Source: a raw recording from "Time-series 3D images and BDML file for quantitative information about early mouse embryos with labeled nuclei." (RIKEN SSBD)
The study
Fifteen living ICR mouse embryos with fluorescent histone H2B (eleven with H2B-mRFP1, four with H2B-mCherry under different imaging conditions) were imaged in 3D every 10 min for about 3.5 days, to develop a method for segmenting nuclei.

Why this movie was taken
It is one of the eleven H2B-mRFP1 recordings, not chosen for any particular event. It shows one preimplantation embryo (strain Jcl:MCH(ICR)) in culture, imaged from the pronuclear stage by confocal fluorescence with a 20x oil lens; no treatment is recorded. Single panel: grey is H2B-mRFP1, marking chromatin (nuclei, mitotic chromosomes, polar-body chromatin). Cell outlines are not labelled. There are 11 frames, 8 h 20 min apart, from 0 h to 83 h 20 min after imaging began; times are inferred from file numbers, and time since fertilisation is unknown. Only every 50th time point is kept, so whole divisions can fall between frames and single nuclei cannot be reliably followed. Each frame is a maximum projection of 51 planes 1.75 µm apart, so nuclei at different depths can overlap. Field 102 x 99 µm, 0.2 µm per pixel (enlarged 4x), lightly smoothed; fixed contrast (gamma 0.55, brightest spots clipped), no bleaching or drift correction.

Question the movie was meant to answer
How do the number, size, shape, brightness and arrangement of labelled chromatin objects compare from frame to frame over the recording?

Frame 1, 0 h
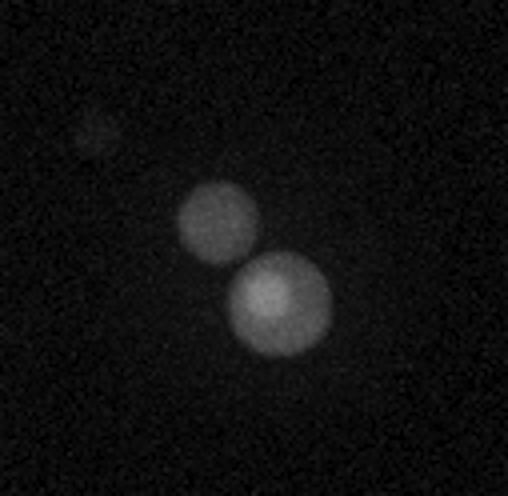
The embryo is a one-cell mouse zygote, still carrying its two parental genomes in separate pronuclei. Normally the pronuclei replicate their DNA while moving together near the cell centre, then their envelopes break down and the chromosomes enter the first mitosis. Cleavage follows without overall growth, so cells and nuclei become more numerous and smaller; the embryo then compacts around the 8-cell stage and forms a blastocyst of trophectoderm and inner cell mass. With H2B-mRFP1 marking chromatin, the recording tests how far this untreated embryo gets in culture, through the number, size and arrangement of its nuclei.

At 0 h the zygote is in interphase: both pronuclei are smooth, round and filled with diffuse H2B, with no condensed chromosomes. They lie close together, apparently touching in projection, at about 16 and 21 µm across. In mouse the larger is usually paternal and the smaller, nearer the polar body, maternal; that assignment is likely here but not proven. A faint object of about 9 µm, some 30 µm from the smaller pronucleus, is probably polar-body chromatin. The brighter, rounded patch of about 9 µm over the larger pronucleus is probably H2B-mRFP1 held in a nucleolus precursor body: small precursor bodies fuse into one large body in mouse zygotes (PMC6101414), and the larger pronucleus of three other zygotes from this study carries a similar patch. A second polar body projected there by chance is much less likely.

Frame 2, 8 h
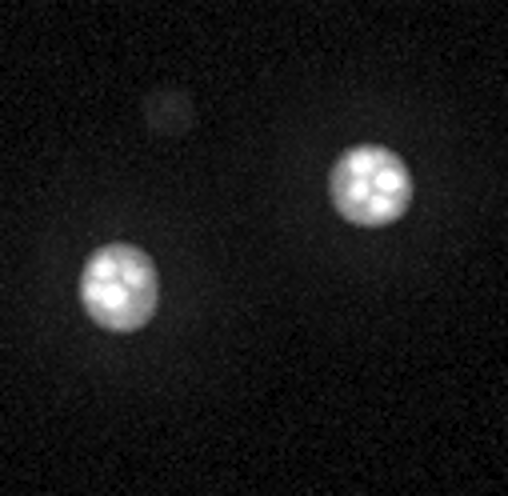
The zygote has completed its first mitosis and is now almost certainly a two-cell embryo. Two separate interphase nuclei, about 54 µm apart, have replaced the adjacent pronuclei. Pronuclear breakdown and chromosome segregation fell between frames, and cytokinesis is inferred from nuclear spacing because cell outlines are unlabelled. The nuclei are similar in size (about 16 to 17 µm), as expected when each daughter inherits a full maternal and paternal chromosome set, unlike the unequal single-genome pronuclei.

Both nuclei are much brighter in H2B-mRFP1, probably because the embryo has kept making the tagged histone and importing it. Each also contains several rounded bright foci of about 4 to 5 µm. Their size and solid form suggest excess H2B in nucleolus precursor bodies, favouring that reading of the 0 h patch, though clustered heterochromatin cannot be excluded. The probable polar body remains faint, consistent with little new histone reaching it.

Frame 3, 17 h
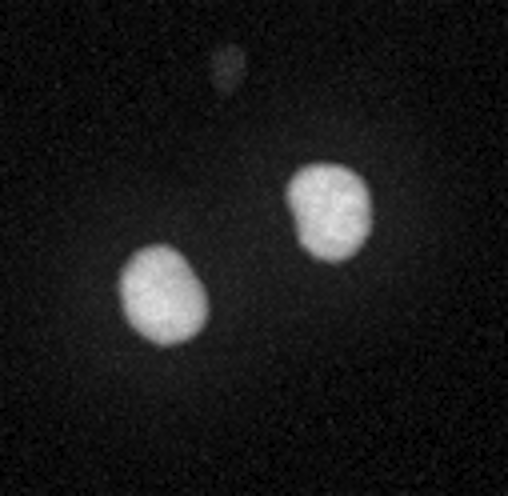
The embryo is still at the two-cell stage: both blastomeres remain in interphase, with no condensed chromosomes. In mouse, this cycle has a short S phase and a long G2, during which the embryonic genome undergoes its major activation. That would fit this long interphase, but transcription is not reported here.

Both nuclei have enlarged to about 17-18 by 20 µm, as expected when they import protein and replicate DNA. H2B-mRFP1 has also redistributed: the large bright foci are gone, leaving nearly even, brighter nucleoplasm with faint mottling. Probably H2B stored in the nucleolus precursor bodies was released and incorporated into chromatin, for example during replication; stable heterochromatin clusters would be less likely to vanish so completely.

The nuclei now lie about 37 µm apart in projection, down from 54 µm, and each is flattened or slightly indented on the side toward its sister. They may have moved within their cells, but embryo rotation could also shorten the apparent spacing; the shifted probable polar body makes that plausible.

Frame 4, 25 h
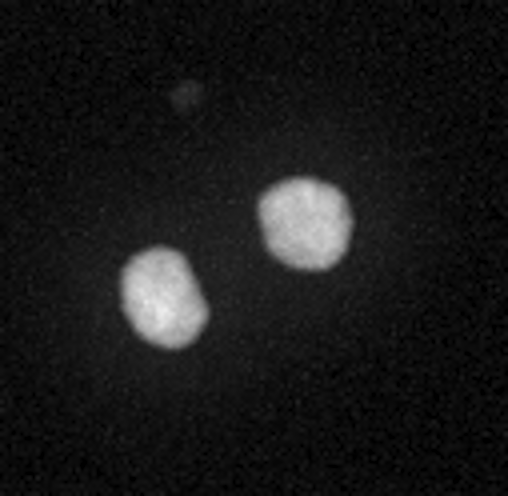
The embryo is still at the two-cell stage, with both blastomeres in interphase: neither nucleus shows condensed chromosomes, at least 17 h after two nuclei were first seen. Mouse two-cell embryos typically spend most of a roughly 20 h cycle in G2, so the blastomeres have probably finished replication and are approaching mitosis. A two-cell block, known in some cultured strains, would look the same so far; only a later division can exclude it.

Growth and histone loading have levelled off. The nuclei measure about 19 µm across and 16 by 20 µm, close to their 17 h sizes, and H2B-mRFP1 remains similarly bright and finely mottled, without the large early foci. Bleaching could hide modest continued synthesis.

The rounder nucleus and the still-faint probable polar body have shifted in broadly the same direction, while the other nucleus has barely moved; projected nuclear spacing is now about 32 µm. Slow turning of the embryo or one blastomere could explain this, as could nuclear migration.

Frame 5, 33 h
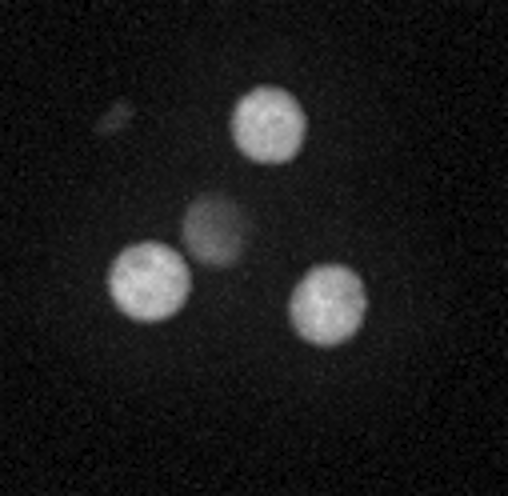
The embryo has left the two-cell stage: both blastomeres have divided and it is now almost certainly a four-cell embryo, which rules out the two-cell block left open at 25 h. Three bright nuclei and one dim one replace the previous pair. Both mitoses fell between frames, so their order is unknown. All four nuclei are smooth and round, without condensed chromosomes, so the new cells are in interphase.

The bright nuclei are about 15-17 µm across, down from 16-20 µm, as expected when cleavage partitions cytoplasm and nuclear import supply without growth. Their H2B-mRFP1 remains bright and finely mottled.

The dim nucleus, roughly 13 by 15 µm, has blurred edges and projects between the others, which lie 36-40 µm apart. It probably sits much deeper, completing the tetrahedral packing common in mouse four-cell embryos; depth-related signal loss explains its dimness better than unequal histone inheritance. The probable polar body remains separate and faint, now looking elongated.

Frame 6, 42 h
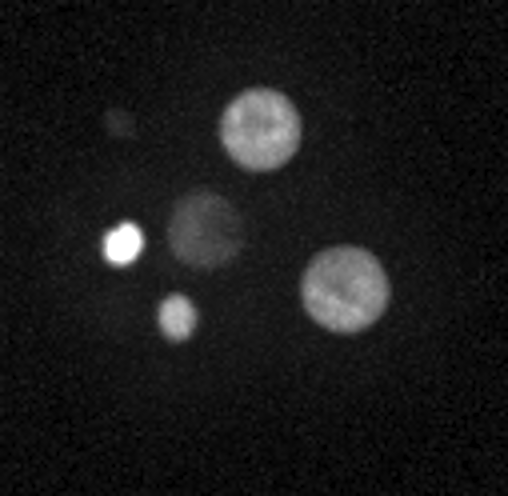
The first of the four blastomeres is dividing, starting the move toward the 8-cell stage. Its interphase nucleus has been replaced by two compact H2B masses, about 8 by 9 and 8 by 10 µm. Their centres are some 18 µm apart, and their midpoint falls almost exactly where that nucleus lay, which favours late anaphase or telophase over pyknotic fragmentation. Packing the same histone into a smaller volume explains the saturated brightness of one mass. Its dimmer partner probably lies deeper or has begun decondensing, but uneven segregation cannot be excluded.

The other three blastomeres remain in interphase, so the embryo's divisions are not synchronous, as is common in mouse. Their nuclei have grown: the two bright ones to about 17 and 18 µm, the deep one to about 15 by 17 µm. They are probably in late S or G2. Their H2B-mRFP1 is dimmer and more mottled, with darker patches that may be nucleoli; dilution during growth or bleaching could explain the dimming. The probable polar body remains faint, at about the level it had at 25 h.

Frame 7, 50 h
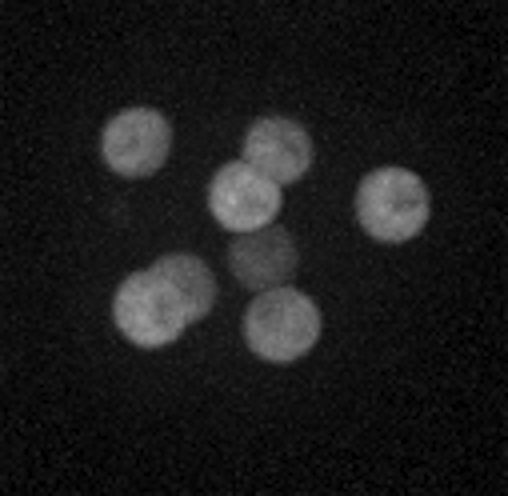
The embryo has completed its third round of cleavage and is now almost certainly at the eight-cell stage: eight round nuclei can be counted, two of the pairs overlapping in projection. The three blastomeres that lagged at 42 h have therefore divided too, though their order fell between frames. All eight nuclei are in interphase, without condensed chromosomes.

The similar nuclear sizes, about 13.5-15.5 µm, and the absence of fragments or micronuclei support normal segregation in the division caught at 42 h and weaken pyknosis. Nuclei are again smaller than before division (15-18 µm), as expected when cleavage shares out cytoplasm without growth.

H2B-mRFP1 is mottled around darker patches, probably nucleoli, and somewhat dimmer than in the brightest 42 h interphase nuclei; dilution, bleaching or depth could contribute. The dimmest nucleus probably lies deepest. The probable polar body is barely detectable. Compaction usually begins at this stage, but it changes cell contacts, which are unlabelled; the nuclei still span about 67 by 52 µm, so nothing here shows the cells drawing together.

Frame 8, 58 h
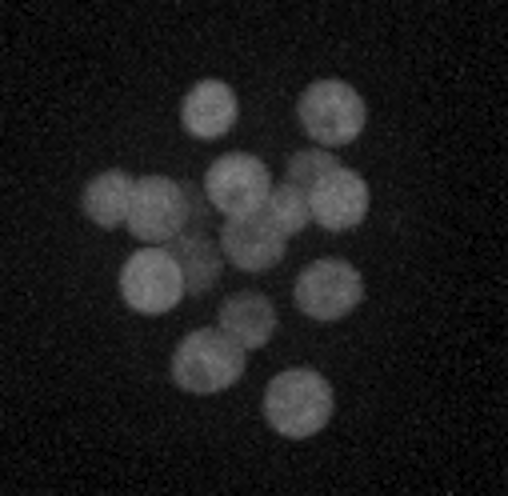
The embryo has completed its fourth round of cleavage and is now probably at the 16-cell stage. Fifteen nuclei can be separated, and a much fainter one, partly hidden behind a brighter nucleus, is probably the sixteenth, lying deep; displaced polar-body chromatin is less likely but possible. If the count is right, all eight blastomeres divided within 8 h 20 min. No condensed chromosomes or fragments are visible, so the daughters are in interphase.

Most nuclei are now about 13-14 µm across, with a few near 10-11 µm, compared with 13.5-15.5 µm before, continuing cleavage without growth. The smallest may have divided most recently or belong to smaller cells. H2B-mRFP1 is dimmer overall, consistent with dilution into new chromatin, bleaching or depth.

In mouse, this round generates the first inner cells, precursors of the inner cell mass. Several nuclei project centrally here, but they could lie above or below the core, and some small nuclei are peripheral, so neither position nor size identifies inner cells.

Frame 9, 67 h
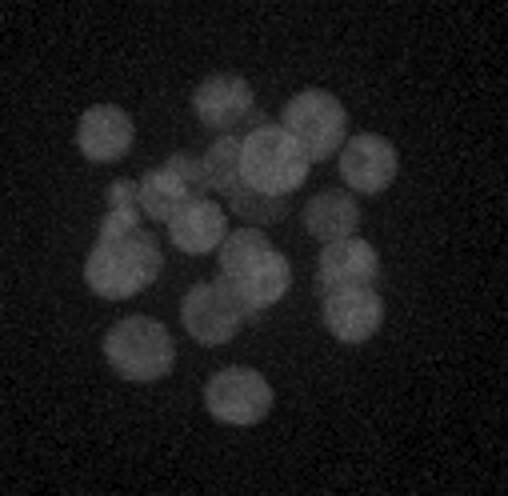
The embryo has moved beyond the 16-cell stage and is probably partway through its fifth round of cleavage. About 20 nuclei can be separated, and several faint overlapping ones raise the likely count to 20-24, short of the 32 expected if every cell had divided. Some blastomeres have therefore probably divided while others lag, although hidden deep nuclei could narrow that gap. No clear mitotic figures are visible.

Most nuclei are about 11-14 µm across; the smaller ones may be new daughters and the larger ones cells yet to divide. At one edge, two small touching H2B objects, about 6-8 µm, are no brighter than interphase nuclei, which argues against condensed chromosomes. They could be a flattened outer nucleus seen edge-on, recent daughters, or fragments of an abnormal nucleus.

H2B-mRFP1 has dimmed further, consistent with dilution or bleaching. Mouse embryos usually begin cavitation around this stage, but no nucleus-free region here clearly marks a blastocoel.

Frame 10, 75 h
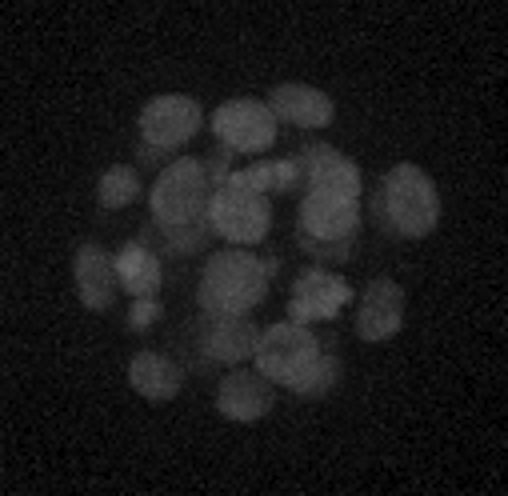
The embryo is still cleaving toward the 32-cell stage, and its outer cells may be starting to form trophectoderm. About 22-24 nuclei can be separated, and faint overlapping ones raise the likely count to 25-29. Several peripheral nuclei are now oval, one about 8 by 13 µm, with long axes roughly along the embryo's outline. This would fit outer cells flattening into an epithelium, although an edge-on view could contribute.

One nucleus has become lumpy and ragged, about 10 by 12 µm, and a beaded strip of H2B about 13 µm long lies elsewhere. Both are roughly 1.4 times as bright as the average interphase nucleus, and in shape and brightness the ragged one resembles prometaphase chromosomes seen in other embryos of this study at 67 h. Mitosis is therefore the likelier reading of the ragged nucleus, and a plate seen edge-on is possible for the dimmer, less even strip. A misshapen or fragmenting nucleus cannot be excluded for either.

A compact spot of about 5 by 6 µm, nearly twice interphase brightness, overlies one nucleus beside a 6 µm object. It could be condensed mitotic or pyknotic chromatin, and it cannot be linked to the small pair seen at 67 h. The nuclei span slightly more in one direction, 65 to about 74 µm, but no clear blastocoel is evident.

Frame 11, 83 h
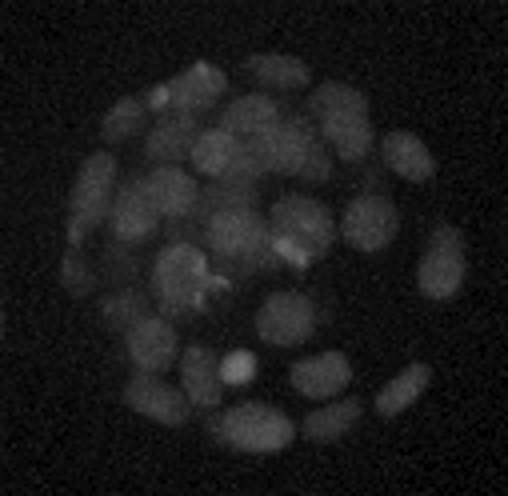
The embryo has probably begun forming a blastocyst, so it has developed in culture from zygote to cavitation. Its nuclei now span about 82 by 80 µm, up from roughly 73 by 68 µm, and surround a nucleus-poor region about 20 µm wide, with most nuclei crowded on the opposite side. In mouse, trophectoderm pumps ions inward and water follows, opening an eccentric blastocoel. Flattening of the outer cells continues: many rim nuclei lie along the outline, the thinnest about 6 by 12 µm. The crowded side may include the inner cell mass, but lineage is unlabelled.

About 28-30 nuclei can be separated, and overlap makes 32 or more likely, so the fifth cleavage is largely complete.

Some cells are probably dividing. An H2B bar of about 4 by 8 µm, twice interphase brightness, resembles a metaphase plate seen edge-on. Ragged bright strands over another nucleus could be condensed chromosomes of an overlapping cell or fragments. A smooth 7 µm ball, nearly three times interphase brightness, could be a pyknotic nucleus or mitotic chromatin, and a 4 µm spot could be a fragment; apoptosis is common in preimplantation embryos (PMC8085119).

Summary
A preimplantation mouse embryo divides without overall growth, sharing its cytoplasm among more, smaller cells, then forms an outer epithelium that pumps fluid into a cavity. This zygote had two interphase pronuclei at 0 h and two similar daughter nuclei by 8 h. Both blastomeres stayed in interphase through 25 h while their nuclei enlarged and loaded H2B-mRFP1, consistent with the long two-cell G2. Four nuclei were present by 33 h. One blastomere was probably in anaphase or telophase at 42 h, ahead of its sisters, and eight nuclei were present at 50 h. About 16 followed at 58 h, 20-24 at 67 h, 25-29 at 75 h, and probably 32 or more at 83 h. From 75 h, peripheral nuclei became oval along the embryo's outline. By 83 h the nuclei surrounded a nucleus-poor region, so early blastocyst formation is likely, although the cavity, cell contacts and lineages were unlabelled.

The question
The movie answers this partly. Number is clear from 0 to 50 h: two pronuclei, then two, four, five chromatin masses with one cell dividing, and eight nuclei. From 58 h, overlap makes counts estimates. Interphase nuclei shrank from 16-20 µm at the two-cell stage to about 11-14 µm at 67 h. They were mostly round until 75-83 h, when many rim nuclei became oval. Mean interphase brightness rose several-fold between 0 and 8 h, when the foci were clipped, stayed near that level through 25 h as the nuclei enlarged, then fell; dilution, bleaching and depth cannot be separated. Arrangement went from adjacent pronuclei through a cluster to a ring-like distribution with an eccentric gap about 20 µm wide at 83 h. Projection limits depth and spacing.

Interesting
1. Both two-cell nuclei held bright H2B foci of 4-5 µm at 8 h that were gone by 17 h, and another embryo of the study did the same. Typical chromocentres form only from the late two-cell stage (PMC7348780), so foci that vanish earlier fit excess histone stored in nucleolus precursor bodies, perhaps until replication uses it. I am moderately sure of storage, less of its use. Test: nucleolar and DNA co-labelling, FRAP, and replication inhibition.

2. One four-cell blastomere divided ahead of the other three (42 h). The asynchrony is fairly certain, but any link to fate is a guess. It could reflect an inherited lead from the previous division or a different cycle length. Test: track lineages in the full 10-min 3D data, then stain for CDX2 and NANOG.

3. Irregular bright chromatin appeared at 75 and 83 h. The ragged nucleus at 75 h resembles prometaphase in other embryos, and the 83 h bar a metaphase plate, so part of it is probably division. The 83 h ball and small spots could instead be dying cells or mis-segregated chromosomes; confidence in death is low to moderate. Test: trace them back through the 10-min stacks, with a caspase reporter in new embryos and lower-light controls for phototoxicity.

